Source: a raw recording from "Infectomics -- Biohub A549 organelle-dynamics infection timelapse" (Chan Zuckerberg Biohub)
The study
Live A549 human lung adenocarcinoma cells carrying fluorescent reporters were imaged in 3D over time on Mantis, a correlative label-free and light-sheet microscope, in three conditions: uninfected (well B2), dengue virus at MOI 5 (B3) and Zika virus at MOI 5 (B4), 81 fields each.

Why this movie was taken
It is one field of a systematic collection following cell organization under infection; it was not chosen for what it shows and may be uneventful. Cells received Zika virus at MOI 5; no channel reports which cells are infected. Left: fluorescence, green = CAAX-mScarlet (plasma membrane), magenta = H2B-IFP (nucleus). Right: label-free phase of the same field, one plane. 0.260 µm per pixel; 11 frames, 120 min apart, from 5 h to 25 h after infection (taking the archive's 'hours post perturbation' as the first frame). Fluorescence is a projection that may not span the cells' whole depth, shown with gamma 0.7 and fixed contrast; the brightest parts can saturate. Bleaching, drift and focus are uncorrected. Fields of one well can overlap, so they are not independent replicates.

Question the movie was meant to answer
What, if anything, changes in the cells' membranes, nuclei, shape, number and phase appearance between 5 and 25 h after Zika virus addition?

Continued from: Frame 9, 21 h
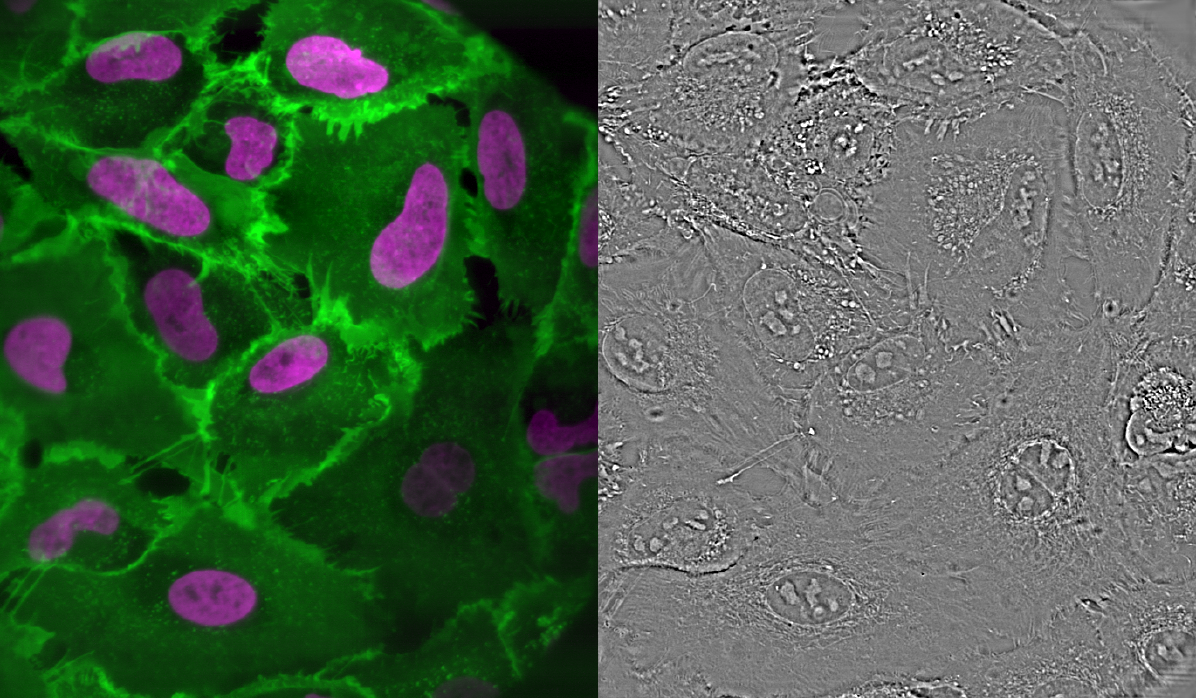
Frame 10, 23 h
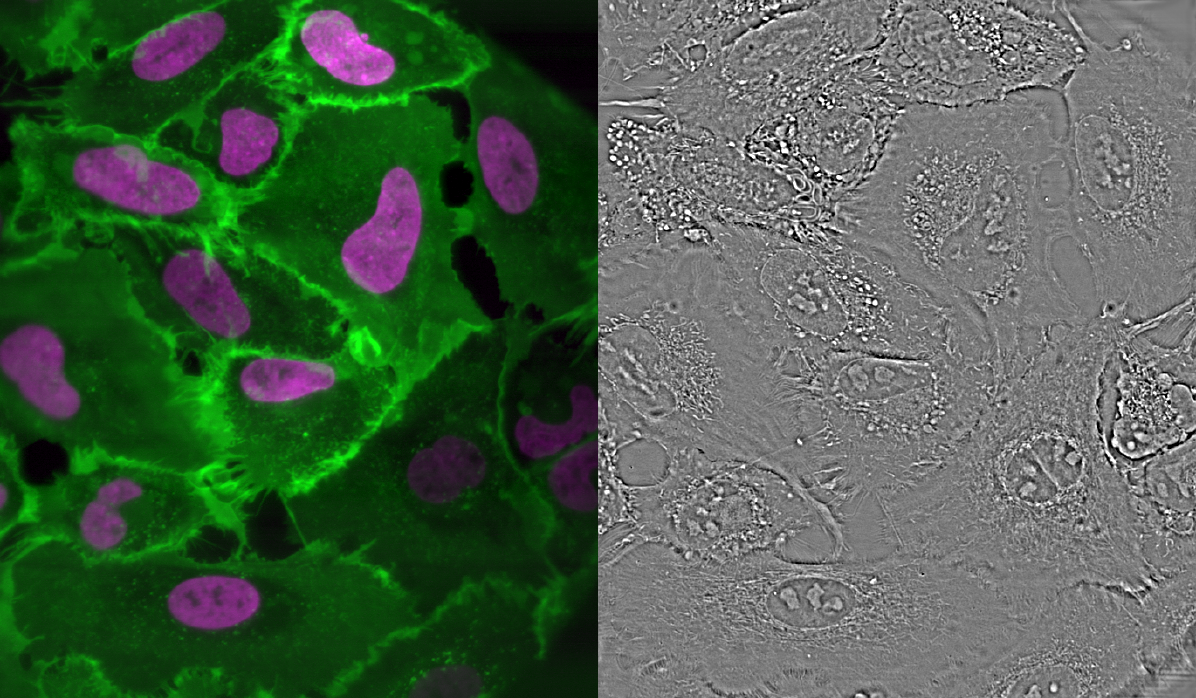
Several cells are contracting while their neighbours advance, and gaps reopen, from about 3% of the field at 21 h to 6% now, still less than at 5 h. The dim cell with the formerly kidney-shaped nucleus has spread across the retraction-fibre web seen at 21 h; a sharp CAAX-mScarlet edge now crosses there, and its nucleus is a fuller oval. The upper-left cell has narrowed, with coarse refractile granules packed at one end. The top cell has withdrawn its comb of finger-like protrusions, leaving a tighter edge and dense granules. Beside the long central nucleus, the gaps have widened further, which supports contacts failing under tension, and the nucleus is now distinctly concave toward its granule mass.

The upper presumed daughter's nucleus has tapered beneath overlapping CAAX, near a newly curled membrane fold, probably a ruffle. At lower left, its sister's bilobed nucleus has folded into a smaller outline, as new holes open around that cell.

At the right edge, the granular or vacuolar cluster beside the crescent nucleus persists and looks broader, making a passing shape change less likely. Stress or infection remain possible, but contraction is still local and the binucleate cell stays flat.

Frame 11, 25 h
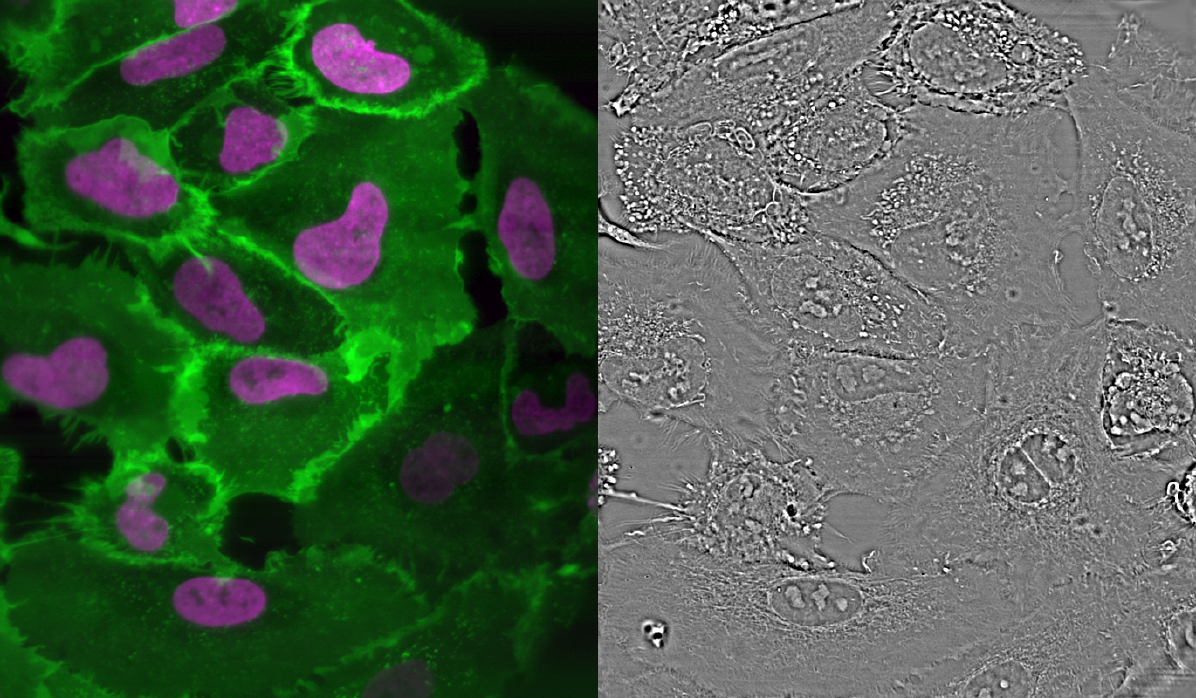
Contraction is now most obvious at lower left, where the lower presumed daughter, with the bilobed nucleus, has pulled into a compact, granular body while its sister stays spread. Long CAAX-mScarlet retraction fibres remain on its outer side, probably held by old adhesions, and broad gaps have opened on both sides. A CAAX patch overlies its upper nuclear lobe, so folding or overlap may contribute to its shape. The cell above has exposed a spiky free edge, and its nucleus is now heart-shaped with even chromatin, which suggests mechanical deformation rather than apoptotic condensation. The long central nucleus has bent further, cupping its granule mass.

The upper-left cell has shortened, and its granules now surround the nucleus. The presumed daughter's curled fold has opened into a broader ruffle, so its membrane remains active.

At the right edge, coarse vacuole-like bodies still fill the cell with the crescent nucleus, and its former neighbour has moved to the field limit beside a refractile body. The binucleate cell stays flat. By 25 h, a few cells look stressed but most remain adherent. In three uninfected fields nuclei stay mostly oval and gaps stay small at this time, so the dented nuclei are compatible with Zika, but no channel shows which cells are infected.

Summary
These A549 cells hold together as a crawling, overlapping sheet. CAAX-mScarlet shows lamellae, filopodia and contacts being remade, while H2B shows nuclei bending as cells move.

At 5 h the cells are flat and adherent, with interphase-looking nuclei and some gaps. Between 5 and 7 h one cell near the centre probably divided: two small nuclei appeared beside a CAAX boundary, grew and smoothed by 9 h and parted by 11 h, although mitosis was not captured. Until 21 h the cells closed more space than they opened, with gaps falling from about 9% to 3% of the field.

From 21 h retraction became more common and gaps returned to about 7%. Cells left membrane fibres and a stretched border opened. The lower presumed daughter, whose nucleus became bilobed at 19 h, had drawn into a compact, granular body by 25 h, while its sister stayed spread. One right-edge cell held a vacuole-like cluster against a crescent nucleus from 21 to 25 h. Most cells stayed attached, and no tracked cell clearly died.

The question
The movie answers this partly, and more so beside other fields.

Nuclear shape separates the wells best. Clearly dented nuclei rise from 15% (5–9 h) to 27% (21–25 h) here, and from 0 to 42% and 10 to 35% in two other Zika fields; in three uninfected fields they fall, from 17–30% to 12–14%. Cells are counted in several frames, and each condition is one well, so this is an association, not proof.

Phase granularity is weaker evidence. Strongly textured area grows from 10% to 25% here and to 20–31% in the other Zika fields, but also rises in uninfected ones, to 12–17%. Gaps reopen late here, but not in the uninfected fields or one of the other Zika fields.

Nuclei in the field drop from about 20 to 14, while uninfected and other Zika fields gain nuclei. Cells cross this field's edges, so that is not evidence of death. In another Zika field a spread cell rounds and its chromatin breaks up by 23 h, so death does occur in the well. H2B dims in uninfected cells too, so bleaching is likely. No marker shows which cells are infected.

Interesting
1. The late granular material often sits in a nuclear concavity: in the crescent-nucleus cell, and beside the central nucleus, which bends progressively from 19 to 25 h. In astrocytoma cells, Zika gathers ER into a compartment that dents the nucleus into a bean shape by 24 h [PMC8699624], and about 80% of Zika-infected A549 cells had replication vesicles clustered on one side of the nucleus by then [PMC13288479]. A normal centrosome–Golgi pole remains possible, since granules lay beside both nuclei before the deep dents. Staining the same cells for dsRNA or NS3, ER and centrosomes would test it.

2. The paired nuclei, split by a sharp phase line, persist for 20 h and turn as a unit. Similar pairs occur in uninfected fields, so this is probably not viral. Failed cytokinesis, fusion or one deeply cleft nucleus are possible; I lean toward binucleate with moderate confidence. Lamin staining and full 3D stacks would decide.

3. Nuclear indentation sometimes coincides with overlying CAAX patches, as at 11 h, but not always, and the late dents at the central nucleus have none. Neighbours may press on nuclei, though the projection hides depth. Stack sections and myosin inhibition could separate neighbour pressure from internal tension.

4. Two presumed sisters, exposed alike, ended differently: one contracted, one spread. Following sisters with an infection reporter would show whether infection status or local tension decides.

